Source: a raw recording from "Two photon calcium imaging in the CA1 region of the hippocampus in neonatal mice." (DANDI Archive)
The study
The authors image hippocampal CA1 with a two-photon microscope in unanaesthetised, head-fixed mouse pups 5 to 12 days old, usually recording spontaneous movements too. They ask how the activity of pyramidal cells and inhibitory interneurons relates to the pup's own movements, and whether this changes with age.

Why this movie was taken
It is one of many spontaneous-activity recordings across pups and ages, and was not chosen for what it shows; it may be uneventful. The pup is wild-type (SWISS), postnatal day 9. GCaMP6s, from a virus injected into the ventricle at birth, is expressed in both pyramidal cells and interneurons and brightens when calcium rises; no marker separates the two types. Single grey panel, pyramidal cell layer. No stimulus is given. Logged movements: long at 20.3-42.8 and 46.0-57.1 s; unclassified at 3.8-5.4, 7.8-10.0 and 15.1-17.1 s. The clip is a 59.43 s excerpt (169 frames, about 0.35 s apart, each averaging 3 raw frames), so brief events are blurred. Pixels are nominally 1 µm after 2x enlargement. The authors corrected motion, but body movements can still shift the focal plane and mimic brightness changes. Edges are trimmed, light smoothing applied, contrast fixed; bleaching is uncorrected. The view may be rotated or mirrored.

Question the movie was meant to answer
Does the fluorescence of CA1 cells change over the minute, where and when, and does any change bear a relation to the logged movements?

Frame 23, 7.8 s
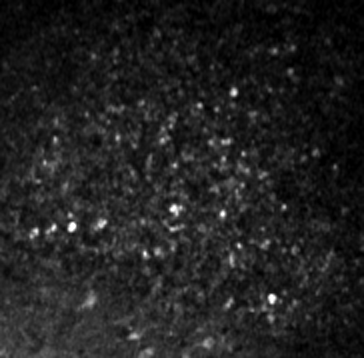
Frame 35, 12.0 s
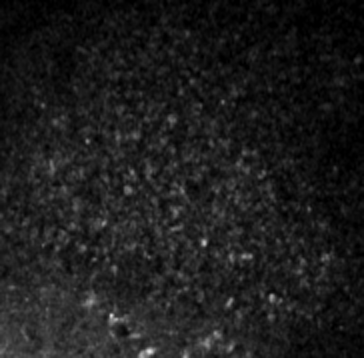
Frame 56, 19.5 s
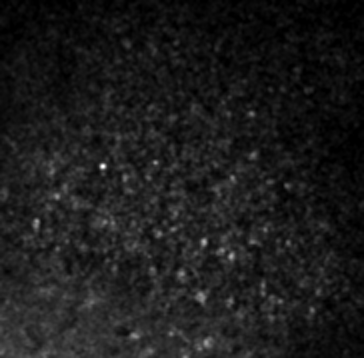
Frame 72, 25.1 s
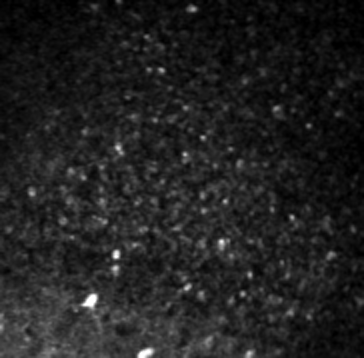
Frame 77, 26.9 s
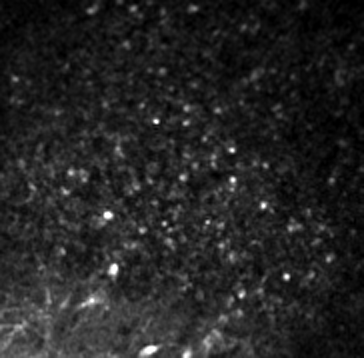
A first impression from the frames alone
Marginal neuropil follows all five movements more closely than CA1 somata do. Seen and noted: the neuropil glow turns up within about a second of every logged onset, ramps for 1-2 s by roughly 15-30%, and falls around the end of each movement. Somatic bouts also form without movement and fade during it. Inference: movement-related axonal or dendritic input may reach CA1 while inhibition, or immature synaptic drive, keeps most somata below firing. A depth shift locked to movement is the main rival, but the ramp and slow decay fit GCaMP kinetics better than an abrupt displacement. Only five movements are available, so this is a lead.

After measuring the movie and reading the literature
Haze beside CA1 layer brightens with pup movements
In one minute from one nine-day-old mouse pup, the diffuse glow at the edge of the hippocampal cell layer rose with all five logged movements, more reliably than the packed cell bodies did, but it also rose once without one, only one of five other recordings repeated the full pattern, and which cells make the glow is unknown.

First, what could not be tested: there is no calcium-insensitive channel, z-stack or cell-type-restricted indicator, so neither depth nor the source of the haze can be settled. Only one of five other movies, from the same pup, repeats the full pattern.

At postnatal day 9, CA1 pyramidal cells are changing from being excited by the pup's own movements to being suppressed after them, while interneurons keep responding (source paper). In this minute from one pup, haze at the lower-left margin of the packed layer rose after 5 of 5 logged onsets, by 7-24% with no offset removed, starting within 0.3-0.8 s, ramping for 1-2 s and decaying over 1-3 s. It separated movement from rest with AUC 0.90-0.94, against 0.61-0.70 for somata. At equal size, 229 of 264 haze patches followed movement, against 38 of 211 layer somata (47 unsubtracted); the patches share one signal and are not independent. Haze inside the layer hardly followed it. The haze was also raised once, at 0-3 s, without a logged movement, and it shares variance with somata, whose mean rose after four of five onsets.

Depth is the serious rival. In favour of calcium, haze rose in three short movements with at most 0.1 pixel of shift and preserved structure, and among frames with less than 0.1 pixel of shift AUC stayed 0.90, against 0.61 for somata. In favour of depth, shift correlates with haze (0.66), structure changes in the first long movement, and removing all proxies cuts AUC to 0.76. Depth probably contributes there.

Whose calcium is open. Some large edge cells follow movement, and fibres light up among them; the paper reports that GABAergic axons brighten after movement at P9-10. That makes processes of local interneurons the economical guess (about 50%, inference). But only 5 of 18 edge cells pass p<0.05, haze far from them is equally movement-linked, and movement keeps the largest weight after visible cells are regressed out. Afferent input (about 20%) would fit this too; a broad lead of haze over cells is suggestive at most. In striatum, a haze that precedes somata proved to be local back-propagating spikes.

Elsewhere, a movement term survives in the first-chosen region of two of five movies, not in all their regions; three are weak, inconsistent or negative, and the same pup's other movie has large haze peaks without logged movement.

Conclusion: a place-specific, movement-linked rise in one pup's margin haze, probably calcium, of unresolved origin and limited repetition. The nearest paper is the source itself; the unlabelled haze trace is the only addition.

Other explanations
(1) Focal-plane shift, about 20% as main cause, a likely contributor in long movements. For: in-plane displacement larger in movement (0.16 v. 0.05 px), r 0.66 with haze; structure changes in the first long movement (correlation with rest 0.63-0.77 v. 0.78 early-late rest, 0.96 split-half); margin structure index correlates 0.89 with haze; regressing out shift and structure cuts AUC to 0.76 and r to 0.33. Against: in the three short movements shift is <=0.1 px, structure 0.84-0.85, haze up 17-23% offset-subtracted; shift changes sign while haze stays high; with only frames below 0.1 px shift (101, 44 of them movement) haze AUC is 0.90 v. 0.61 for somata, 234 v. 213; matched on layer structure AUC 0.98 (n=88), on margin structure 0.89 (only 10 movement frames). In-plane shift and structure are indirect proxies for depth. 
(2) Afferent input or subthreshold dendrites (first reader's inference), about 20%. For: movement term left after visible cells; haze-to-cell correlations are skewed toward haze leading (edge cells 0.58 at zero, 0.62 at +1.4 s; somata 0.39, 0.42 at +0.4 to 0.7 s), but the peaks are broad and untested for significance. Against: pan-neuronal indicator cannot separate it from local processes. 
(3) Light or gain change, about 3%: the dark top-right corner also tracks movement (AUC 0.87-0.91) but moves 12 units v. 85; AUC after subtracting it 0.94. 
(4) Chance or log error in this excerpt, with weak repetition, about 7%. 
Pooling many processes helps haze look cleaner than sparse somata, but layer patches of equal size do not show the effect.

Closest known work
NEAREST: PMC9363116 (opened). Same: data, age, behaviour, movement-activated interneurons and GABAergic axons beside pyramidal cells changing to inhibition. Left as new: only that unlabelled haze at the layer's edge tracks 5 of 5 movements in one minute of one pup, beyond what visible cells predict. PMC6338468 (opened): striatal cholinergic neuropil precedes somata, traced to back-propagating spikes, not input; different region, age and cells. PMC7486410 (opened): early-born CA1 GABA cells active in locomotion, adult somata. PMC7438055 (opened): same laboratory lists neuropil activation as a contaminant in such recordings. PMC10808551 (abstract only): adult hippocampal PV interneurons increase with running speed. PMC10217913 (abstract only): somatosensory drive of neonatal early sharp waves.

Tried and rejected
Phase correlation failed on a library argument, replaced by FFT cross-correlation. Margin structure index rejected as a clean depth measure because it rises with signal. 'Edge cells explain the haze' was tested and not supported. Surround subtraction as the source of the soma-haze difference was tested and rejected. 
RAW-DATA HANDLING: averaging three raw frames blurs onsets by about 0.35 s and cannot create movement locking; the fixed display range and 8-bit depth make steps of about 3-4 units against a haze range of 85. No projection was made. Bleaching would lower later frames and cannot produce five rises. EXCERPTING could matter: 507 of 12500 raw frames were seen, with five onsets, so this minute may be unusually clean. 
Searches found no matching pup or CA1 neuropil-movement paper; not proof of absence.

